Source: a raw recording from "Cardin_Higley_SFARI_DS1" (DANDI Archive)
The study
Widefield calcium imaging of neocortex in awake, head-fixed mice, comparing control, MeCP2 knock-down and MeCP2 overexpression animals. MeCP2 regulates gene expression; its loss causes Rett syndrome and its excess MECP2 duplication syndrome.

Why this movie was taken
It is one of many recordings made to compare large-scale cortical activity between groups; the clip was not chosen for what it shows. Male mouse 112, CRISPR MeCP2 knock-down; no stimulus listed. Dorsal neocortex, both hemispheres from above; the picture may be rotated or mirrored. GCaMP (470 nm excitation) brightens with pooled activity of many cells per pixel; the authors corrected for blood flow. Left: fluorescence, fixed contrast, gamma 0.7. Right: dF/F against each pixel's clip mean, -4.8% (black) to +4.8% (white), smoothed, dim and noisy pixels damped. Midline and rear-vein changes are likely residual blood signal; mottling is noise. 200 frames, 0 to 59.7 s, about 0.3 s apart, each averaging three raw frames; lines subsampled and interpolated. No motion or bleaching correction by the clip makers. Scale not recorded. Wheel speed (2 s means): running at 21-37 cm/s until about 34 s, 0-2 at 34-40 s, 9-28 at 40-56 s, 0 at 56-58 s, then 22. The face-movement index is 37-46 in most bins and 21-32 at 34-40 s and 54-58 s.

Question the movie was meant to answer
How does calcium signal vary across the dorsal cortex over time, and does it relate to running and face movement?

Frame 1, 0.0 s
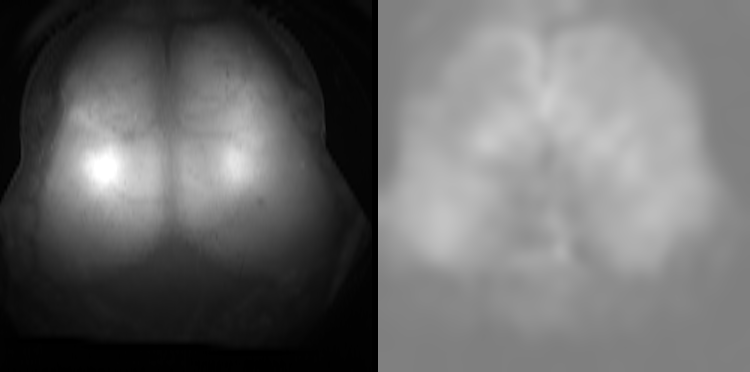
Cortical neurons across both hemispheres are modestly more active than their one-minute average, in a mouse that is already running. GCaMP in these cells binds the calcium that enters during spiking and synaptic input, so each pixel pools many cell bodies, dendrites and axons. Sensory and motor areas exchange signals through local circuits, the thalamus and the corpus callosum, which tends to make matching areas of the two hemispheres rise and fall together. In other studies, locomotion and facial movement accompany arousal, when acetylcholine and noradrenaline shift cortical excitability. The recording asks how this activity follows running and face movement, here with MeCP2 reduced; one animal cannot reveal the knock-down's effect.

At this moment, dF/F is raised by perhaps one to two percent over much of both hemispheres, strongest in paired patches flanking the midline at mid-cortex, probably somatosensory or adjacent motor territory, and in posterolateral cortex, probably visual or neighbouring areas. Posteromedial cortex, likely retrosplenial, stays nearer its mean. The rough bilateral match fits a shared, running-related state, though uncorrected bleaching could also lift an opening frame. The intense foci in raw fluorescence probably reflect uneven indicator expression or illumination, since dF/F shows no matching peaks there.

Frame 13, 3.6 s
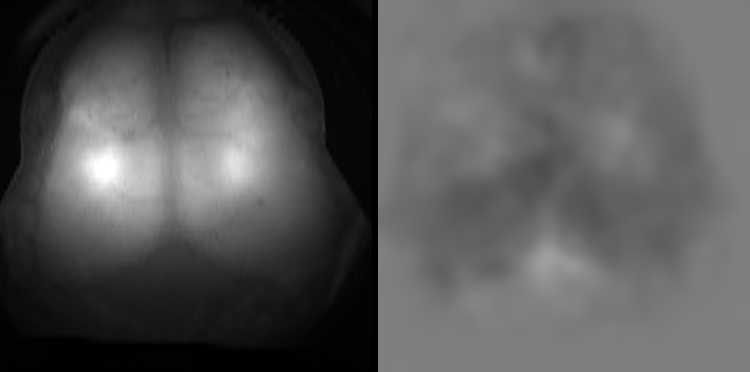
Cortical activity rises and falls within seconds while the mouse keeps running. The initial elevation drains to about one percent or less by 1.2 s. A mid-cortical patch in one hemisphere, probably somatosensory or adjacent motor cortex, then rises alone to about two percent at 1.5 s, and both hemispheres are raised at 1.8 s, most in the paired patches. The patch that led fades first, while its partner stays raised at 2.4 s, so the two are coupled but not locked. A unilateral limb or whisker movement, relayed to the partner area across the callosum, could produce such a sequence, but neither was measured. Activity then sinks below the mean almost everywhere by 3.6 s. The deepest drop is in posteromedial cortex, probably retrosplenial, and neighbouring posterior areas, while the mid-cortical patches stay closer to their mean, perhaps sustained by limb or whisker feedback.

Since running stays fast throughout, a steady locomotor state alone cannot explain these swings; brief movements or internal arousal fluctuations might. The quick fall and rebound also make bleaching an unlikely main cause of the opening lift. The rear midline flare at 1.8–2.4 s is likely residual venous signal. It appears after the first patch has risen, and is still present at 3.3 s over cortex that has fallen below its mean, so it does not account for the patch response, although it may add to the broad rebound.

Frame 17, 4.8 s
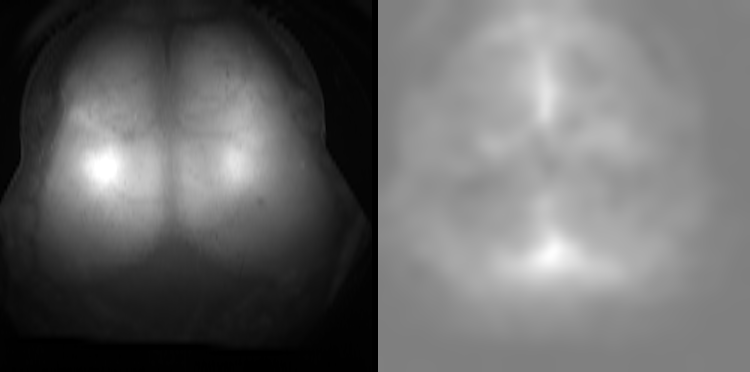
Cortical activity probably swings back up from its trough, but blood contributes heavily to the signal here. At 3.9 s the low is deepest in posterolateral cortex of both hemispheres, probably visual and neighbouring areas, while frontal and mid-cortical territory stays nearer its mean. Mid-cortex recovers first, with one hemisphere's patch leading at 4.2 s. Posterior cortex follows by 4.5 s, and by 4.8 s both hemispheres are slightly above the mean, with modest paired mid-cortical peaks. This staggered, roughly bilateral recovery suggests a shared arousal or movement-related drive reaching areas at different times, perhaps through thalamic and callosal pathways.

The largest rises, however, follow the midline and the rear veins, where the dural sinuses run. Haemoglobin there absorbs light, so imperfectly corrected changes in blood volume or oxygenation can mimic calcium. Since the rear venous signal climbs alongside the cortex, some of the diffuse lift may be vascular. Running remains fast, so locomotion alone does not explain the rebound.

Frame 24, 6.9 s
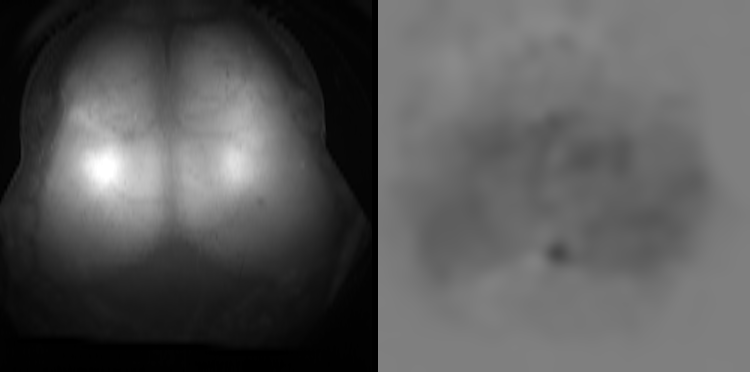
Cortical activity probably dips posteriorly, partly rebounds, then sinks across mid- and posterior cortex while running stays fast. By 5.4 s posterior areas, probably visual and retrosplenial, have fallen below their mean, while a mid-cortical patch in one hemisphere outlasts its partner. By 6.0 s, posterolateral cortex of that same hemisphere is raised more than its counterpart, while anterolateral cortex on both sides is low, so areas do not simply follow one global drive. By 6.9 s both hemispheres are low, including the mid-cortical patches, with frontal cortex nearer its mean. That weakens my earlier idea that steady limb or whisker feedback sustains those patches.

The rear venous signal peaks at 6.0–6.3 s and is below its mean by 6.9 s. A vascular cause remains possible at this speed, because large draining and dural veins lose blood quickly when other mice start to run (PMC11931294), although no start is recorded here. Sideways brain movement is far too small to produce a change of four to five percent. The neighbouring posterior rise is therefore uncertain, though its one-sidedness leaves room for local neural activity.

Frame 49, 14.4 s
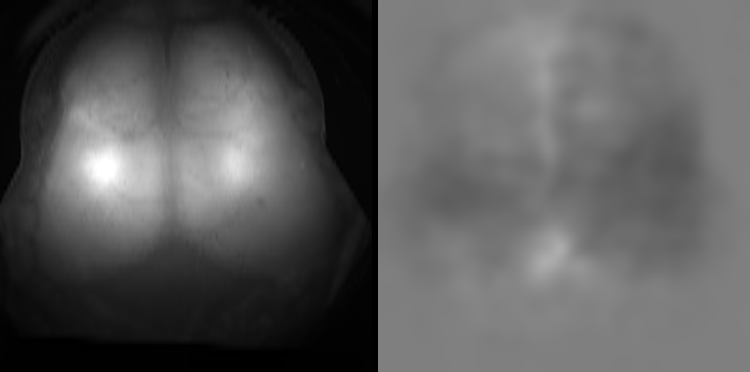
Frontal and posterior cortex fluctuate partly independently while the mouse keeps running. Posterior areas, probably visual and retrosplenial, are low in both hemispheres at 8.1 s and return near their mean by 9.3 s. At 10.2 s frontal and medial cortex are about one percent low while visual areas stay nearer their mean. Posterior areas then sink with mid-cortex into a deeper bilateral trough at 12.0 s, when frontal cortex, probably motor, stays near or slightly above its mean. By 13.2 s frontal and lateral cortex rise together while posteromedial cortex lags; by 14.4 s lateral and posterior areas are low again, more extensively in one hemisphere. Shared arousal could set the bilateral swings, with regional thalamic or motor-related inputs probably adding the front-to-back difference, which can go either way. Sustained running alone explains neither.

The rear venous signal is mostly high at 9.3–10.8 s but low at 13.2 s, when cortex is most raised, so it does not simply drive the cortical signal as the 4.8 s coincidence hinted. The anterior midline is dark at 10.2 s and bright around 13.2 s, however, moving with the frontal signal, so residual blood may exaggerate both frontal changes.

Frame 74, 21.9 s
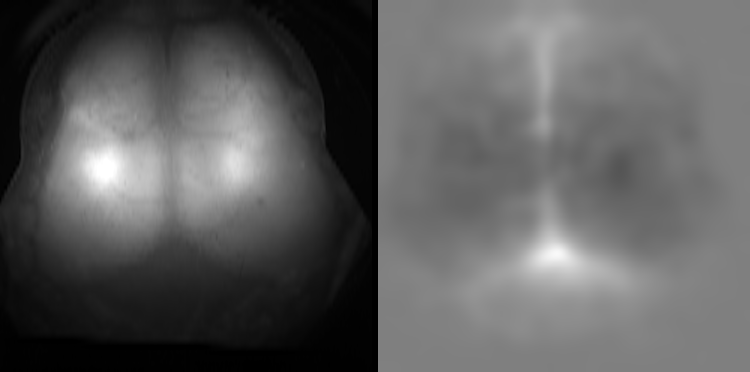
Cortical activity keeps swinging over a second or two, with three differently weighted rises between troughs, while the mouse runs without pause. Frontal and posteromedial cortex, with mid-cortex of one hemisphere, rise by up to two percent at 15.6–16.2 s, while posterolateral areas, probably visual, gain less. Mid- and posterior cortex are low again by 16.8 s and lower at 17.4 s. At 18.0–18.3 s nearly all of dorsal cortex is above its mean, most over posteromedial cortex, probably retrosplenial, and including paired mid-cortical patches and posterolateral areas. A shared arousal or movement-related drive could recruit such separate areas together. The rise is gone by 18.9 s, a smaller one at 19.8 s favours medial and frontal cortex, and posterior cortex is about 1.5% low on both sides at 20.7 s.

By 21.9 s posterolateral cortex has moved partway back toward its mean while mid-cortex stays about one percent low. That differs from the recovery at 3.9–4.8 s, when mid-cortex led, and argues against one stereotyped wave, though the difference is only a few tenths of a percent.

The rear venous signal brightens at 17.7 s, just before the 18.0 s rise, so blood may inflate that rise, especially posteriorly. It is strong again at 21.9 s over a low mid-cortex, further evidence that the two can separate.

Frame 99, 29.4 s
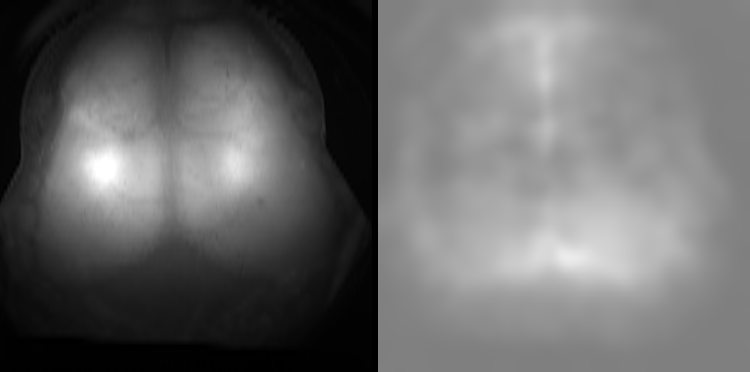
Posterior cortex, probably visual and retrosplenial, changes partly on its own, passing through a deep trough before becoming the most active territory, while the mouse still runs fast. After a brief broad rise at 22.5 s, frontal cortex is slightly low at 23.1 s. By 23.4 s posterolateral cortex has risen about two percent in both hemispheres while mid-cortex stays near its mean, and by 23.7 s lateral areas beside it are low. This reverses the front-to-back pattern of 12.0 s, so visual areas can be driven without motor and limb areas. At 25.5 s much of one hemisphere is about one percent low while frontal and mid-cortical areas of the other are near their mean. At 27.0 s the drop concentrates in paired mid-cortical patches and posterolateral cortex of both hemispheres. Activity rebounds above its mean at 27.9 s and dips again at 28.8 s, and by 29.4 s posterior cortex is clearly raised on both sides, more strongly in one hemisphere, with mid-cortex lagging. A brief arousal change or visual input from self-motion could produce this, but neither was measured.

The rear venous signal falls and rises with cortex at 27.0 and 29.4 s, so blood probably contributes. However, it was as strong at 24.3 s without a comparable posterior rise, which leaves room for neural activity.

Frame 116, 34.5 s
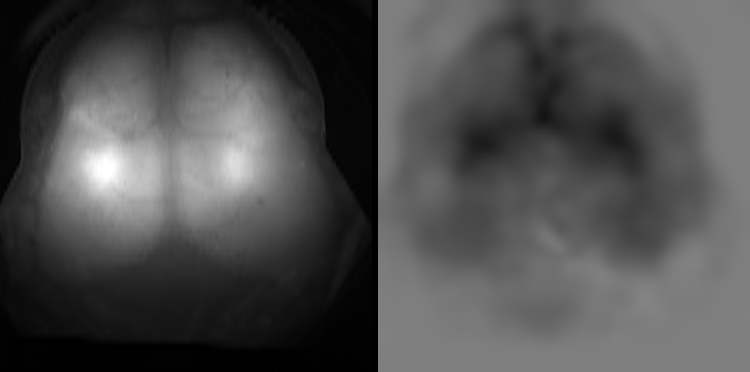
Cortical activity falls abruptly across both hemispheres as the mouse stops running, the first swing in this clip to line up with a change in behaviour. Before that, the posterior rise fades by 30.3 s, mid- and posterior cortex dip at 31.2 s, and most areas are slightly raised at 32.7 s and near their mean at 33.6 s. By 34.5 s paired mid-cortical patches, probably limb somatosensory and adjacent motor cortex, show their deepest drop so far. Frontal and posterolateral areas fall less, and posteromedial cortex, probably retrosplenial, is relatively spared.

Lost limb feedback and motor drive could explain the focus on those patches, partly reviving the idea I weakened at 6.9 s. Lower arousal, consistent with the reduced face-movement index, could add the broader fall. The two-second wheel averages cannot show which changed first. The dark anterior midline probably reflects residual blood signal, and brain movement on stopping may contribute, but neither readily explains the matched lateral patches.

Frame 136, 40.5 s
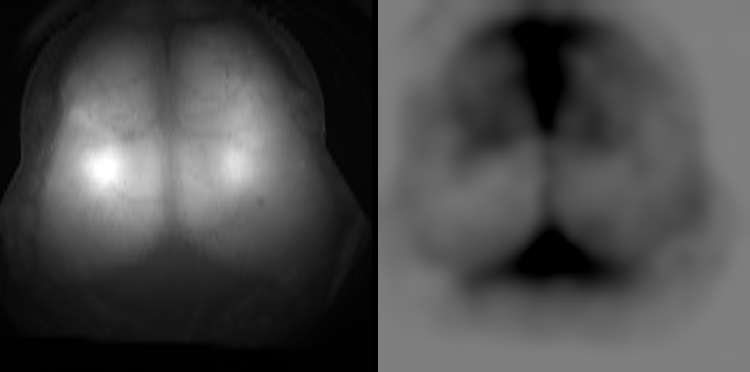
Paired mid-cortical areas, probably limb somatosensory and adjacent motor cortex, stay suppressed through the stop, whereas dips during running usually reversed within a second or two. They reach about five percent or more below their mean at 35.1–36.6 s, beyond the display limit, and partly recover to about -3.5% by 37.5 s while the wheel is still almost motionless. They then hold near that level, with a shallow second dip around 38.1–38.4 s, and remain the lowest lateral cortex through 39.6 s. Posterior cortex, probably visual and retrosplenial, averages only about -1.5% during the stop. This fits loss of limb feedback and motor drive; in other mice the signal over limb motor cortex also rises with running speed (PMC5883328). The early partial recovery suggests an added stopping-related transient, perhaps inhibition or falling arousal.

By 40.5 s, around when running resumes, the patches are shallower and posterior cortex is slightly closer to its mean but not above it. Two-second wheel averages cannot show whether cortex or movement changed first.

The anterior midline stays dark after the patches begin recovering. The rear vein first dims together with the cortex at the stop, then darkens well beyond it from about 37.5 s. That second step suggests a slower vascular response, perhaps veins refilling with blood. The vein is darkest at 40.2–40.5 s, as the patches rise, which argues against blood alone driving the cortical recovery.

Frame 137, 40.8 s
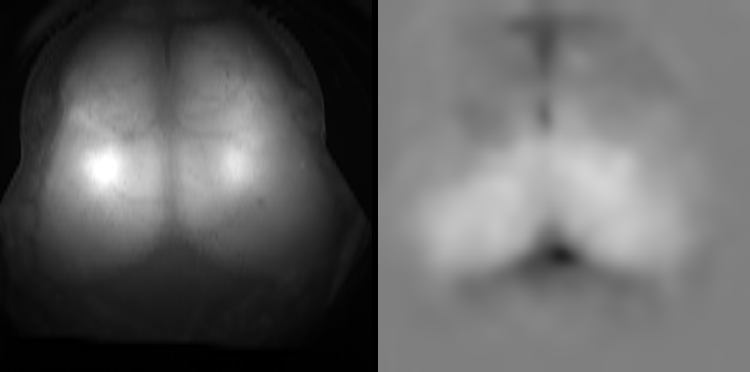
Activity jumps across nearly all of dorsal cortex around the time running resumes, and posterior cortex stands out mainly because it starts from a shallower low. Within 0.3 s probable visual, retrosplenial and neighbouring parietal areas gain about 3.5–4%, the paired mid-cortical patches gain about as much, and frontal cortex gains about 2.5%. Posterior areas therefore end more than two percent above their mean, the patches about 0.5 and 1.5% above, and frontal cortex just below. A drive shared by most of the cortex fits this better than one aimed at posterior areas. In other mice cholinergic and noradrenergic axons carry a behavioural-state signal that is coordinated across dorsal cortex (PMC10238096); returning limb feedback and self-motion vision could add to it. GCaMP can brighten this fast, but the two-second wheel averages cannot show whether cortex or movement led.

The anterior midline and rear venous signals lighten in the same step. Large draining and dural veins lose blood quickly when mice start to run (PMC11931294), and such vascular changes alone brighten calcium-insensitive GFP across dorsal cortex (PMC12119086). Residual blood signal could therefore inflate the jump, but a gain larger over posterior cortex than over the rear vein still favours a neural component.

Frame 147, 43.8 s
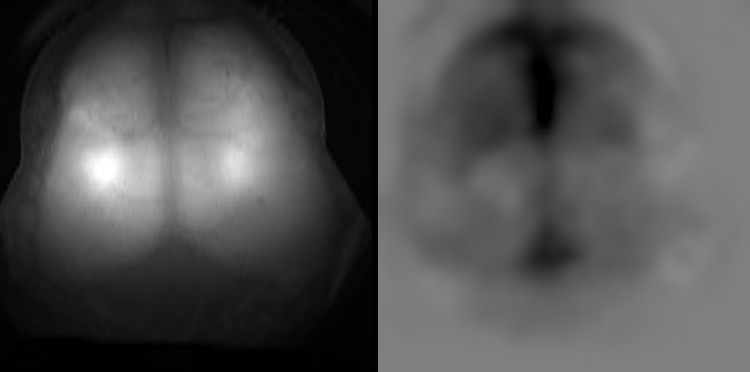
The restart-related activation peaks almost together across dorsal cortex, then collapses although the mouse keeps running. By 41.1 s posterolateral cortex, probably visual, and posteromedial cortex are about four percent above their mean, the mid-cortical patches, probably limb somatosensory, three or more, and frontal cortex, probably motor, nearly two. One patch and one side's frontal cortex edge higher by 41.4 s. Measured from their lows, the patches have risen most, by six to seven percent, and all areas pass half of their rise within about 0.1 s, so any forward spread is too fast to resolve here. Activity fades slightly at 41.7 s; by 42.3 s posterior areas are near their mean and frontal cortex is below it. The response is therefore transient, as expected if movement onset or a brief arousal surge drives it, with adaptation or inhibition perhaps ending it.

A mid-cortical patch then rises in one hemisphere at 42.9 s with little matching response in its partner, probably local sensorimotor activity. By 43.8 s frontal cortex and that same patch are the lowest territory, with posterior areas less depressed.

The rear vein stays below its mean through the cortical peak and rises above it only at 42.9–43.2 s, so it does not share the time course of the surge. The very dark anterior midline at 43.8 s means residual blood signal may exaggerate the frontal drop.

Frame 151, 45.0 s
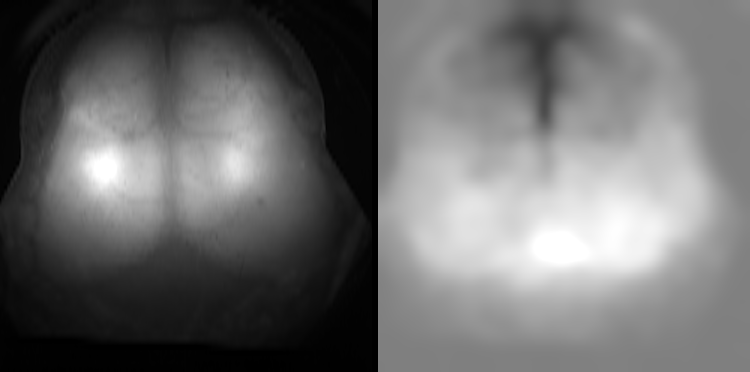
Mid- and posterior cortex switch on abruptly again in both hemispheres, without a recorded stop. Paired mid-cortical areas, probably limb somatosensory and adjacent motor cortex, first dip a little further at 44.1 s, with frontal cortex also low. Posterior and lateral cortex then creep back toward their mean, and one hemisphere rises more than one percent above it by 44.7 s. By 45.0 s probable visual, retrosplenial and parietal areas stand three to four percent above their mean on both sides. Mid-cortex gains two to three percent in the same step, close to the posterior gain, but from a deeper start, while frontal cortex gains about one and stays near or below its mean.

The drive therefore reaches mid- and posterior cortex together and frontal cortex less. Arousal, a change of speed or self-motion vision could supply it. The preceding low in frontal and mid-cortex resembles a mild version of the stop, and wheel speed averages only 9 cm/s in this bin, so a brief slowing or pause followed by renewed effort is possible and would make this another restart response.

The rear vein, however, goes from near its mean to beyond the display limit in the same step, and tissue behind the cortex brightens too. The brain does not shift sideways enough to matter, so residual blood signal or a change of focus probably inflates the jump.

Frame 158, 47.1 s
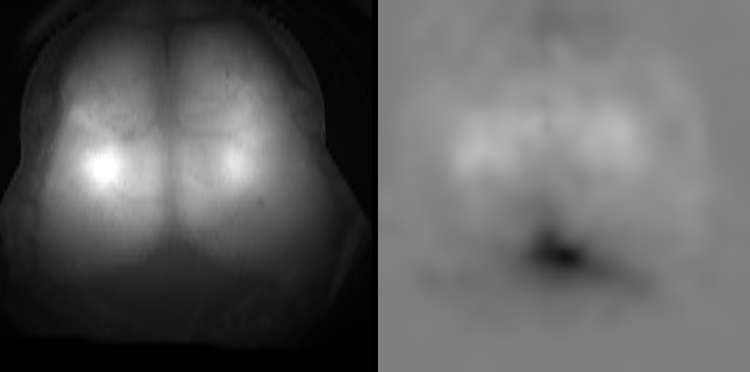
The surge grows into nearly all of dorsal cortex, then subsides within about a second, leaving mid-cortex the most active territory. Posterior areas peak at 45.3 s, near the display limit, when frontal cortex, probably motor, has risen about one percent above its mean. Mid- and frontal cortex peak at 45.6–45.9 s, one or two frames later. Posterior cortex thus leads slightly here, whereas at 40.8–41.4 s the areas rose almost together, so a fixed back-to-front order is not established. Activity is still high at 45.9 s and falls over 46.2–46.5 s.

Paired mid-cortical patches, probably limb somatosensory and adjacent motor cortex, become clearer by 46.8 s and stay about two percent raised at 47.1 s, while posterior cortex returns to near its mean. Continued limb feedback could sustain them, since running goes on, now faster on average.

The rear vein peaks with cortex, then darkens steadily from 46.5 s, after most of the cortical fall. A delayed rise in blood volume could contribute, but the shared peak still suggests residual blood signal or a focus change exaggerated the surge.

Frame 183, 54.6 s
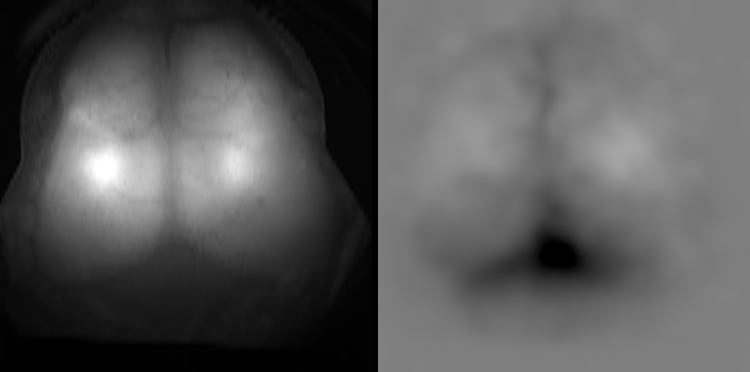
Cortical activity rises broadly three more times, with a global dip during running between the last two. By 48.3 s nearly all of dorsal cortex is raised in both hemispheres, strongest in a mid-cortical patch on one side, which reaches four percent at 48.6 s. The rear vein climbs by about five percent in the same second, from beyond its dark limit to near its mean, so residual blood signal may add to this rise as it may at 45.0 s. Shared arousal or movement-related drive is still plausible.

The surge is gone by 49.5 s, but paired mid-cortical patches, probably limb somatosensory and adjacent motor cortex, outlast it and remain similar on the two sides until about 51.3 s. A second rise at 51.6–51.9 s favours mid-cortex and one hemisphere's posterolateral area. At 52.5–53.1 s posterior and frontal cortex fall one to two percent below their mean while the patches stay nearer theirs, so a broad drop need not follow a stop. Activity recovers by 53.7 s, and at 54.6 s the patches, now stronger on the other side, are the only clearly raised areas. Limb feedback may support both, with local inputs shifting the balance.

The rear vein is at the dark limit during the 52.5–53.1 s dip and again at 54.6 s, so blood may exaggerate the posterior drops. The face-movement index is also lower in this last bin, hinting at falling arousal, although the wheel average still shows some running.

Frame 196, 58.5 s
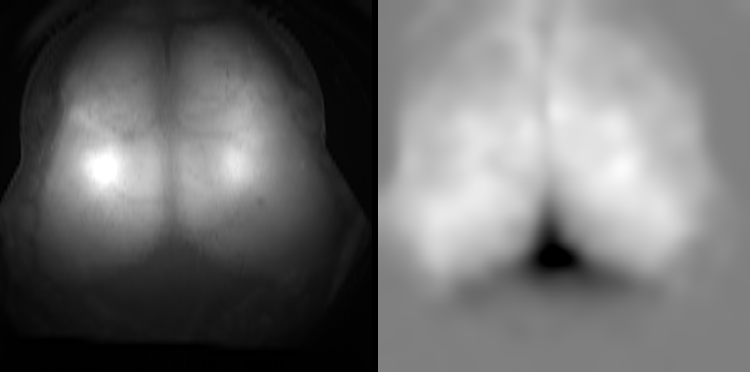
Cortical activity repeats the stop-and-restart pattern: mid-cortical areas fall as running ends, then nearly all of dorsal cortex surges around the time it resumes. Paired patches, probably limb somatosensory and adjacent motor cortex, go from raised at 54.6 s to 1.5–2% below their mean by 55.2 s and reach about -3.3% at 56.7 s, less deeply than at the first stop. Posterolateral areas stay near -1%. This second occurrence strengthens the case for lost limb feedback and motor drive.

Posterolateral cortex is back near its mean by 57.3 s, largely because it had fallen least, since the patches gain at least as much over the same interval. The surge's first large step comes at 57.9 s and is greatest in the patches and frontal cortex, unlike the slight posterior lead at 45.0 s, so these surges have no fixed starting area. Recovery therefore begins in the zero-speed bin, perhaps through arousal or motor preparation, but the main surge straddles the bin's end and cannot be placed before running. By 58.5 s posterolateral and mid-cortex are more than three percent raised in both hemispheres, with frontal cortex less so.

The rear vein stays close to or beyond the dark limit throughout, so its signal does not simply spread into the surge. The anterior midline lightens abruptly alongside cortex, however, so residual blood signal may still exaggerate it.

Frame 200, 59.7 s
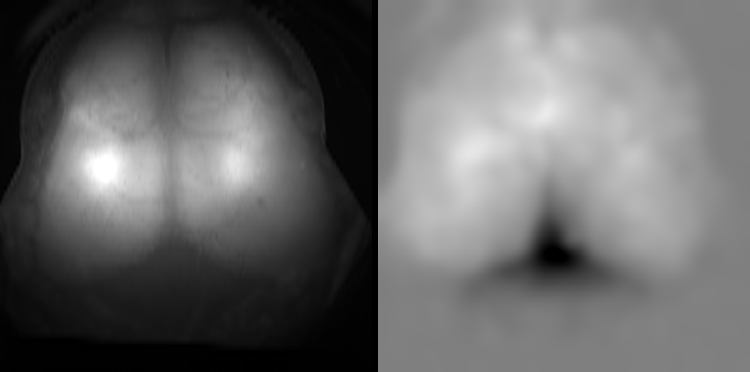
Cortical neurons reach the peak of the restart surge and then partly quiet within about a second, leaving a locally sustained mid-cortical response. At 58.8 s mid- and posterolateral cortex approach the display limit in both hemispheres, with frontal cortex less raised. By 59.1 s activity has shifted forward toward frontal and anterior midline territory, and the stronger lateral patch, probably limb somatosensory cortex, has moved to the opposite hemisphere. That patch outlasts the fall at 59.4 s, still about 3.7% raised against about 2.6% in its partner; local limb input could sustain it. By 59.7 s posterior and frontal areas remain about one to two percent raised and the patches two to three, so the surge has adapted but not ended, as a brief movement- or arousal-related drive on top of renewed running might produce.

The rear vein jumps to about two percent above its mean at the peak and is near or beyond the dark limit again by 59.4 s, so the separation I stressed at 58.5 s does not hold for the peak. Residual blood signal or a focus change probably exaggerates it, and may also add to the anterior midline, though neither readily explains the one-sided patch.

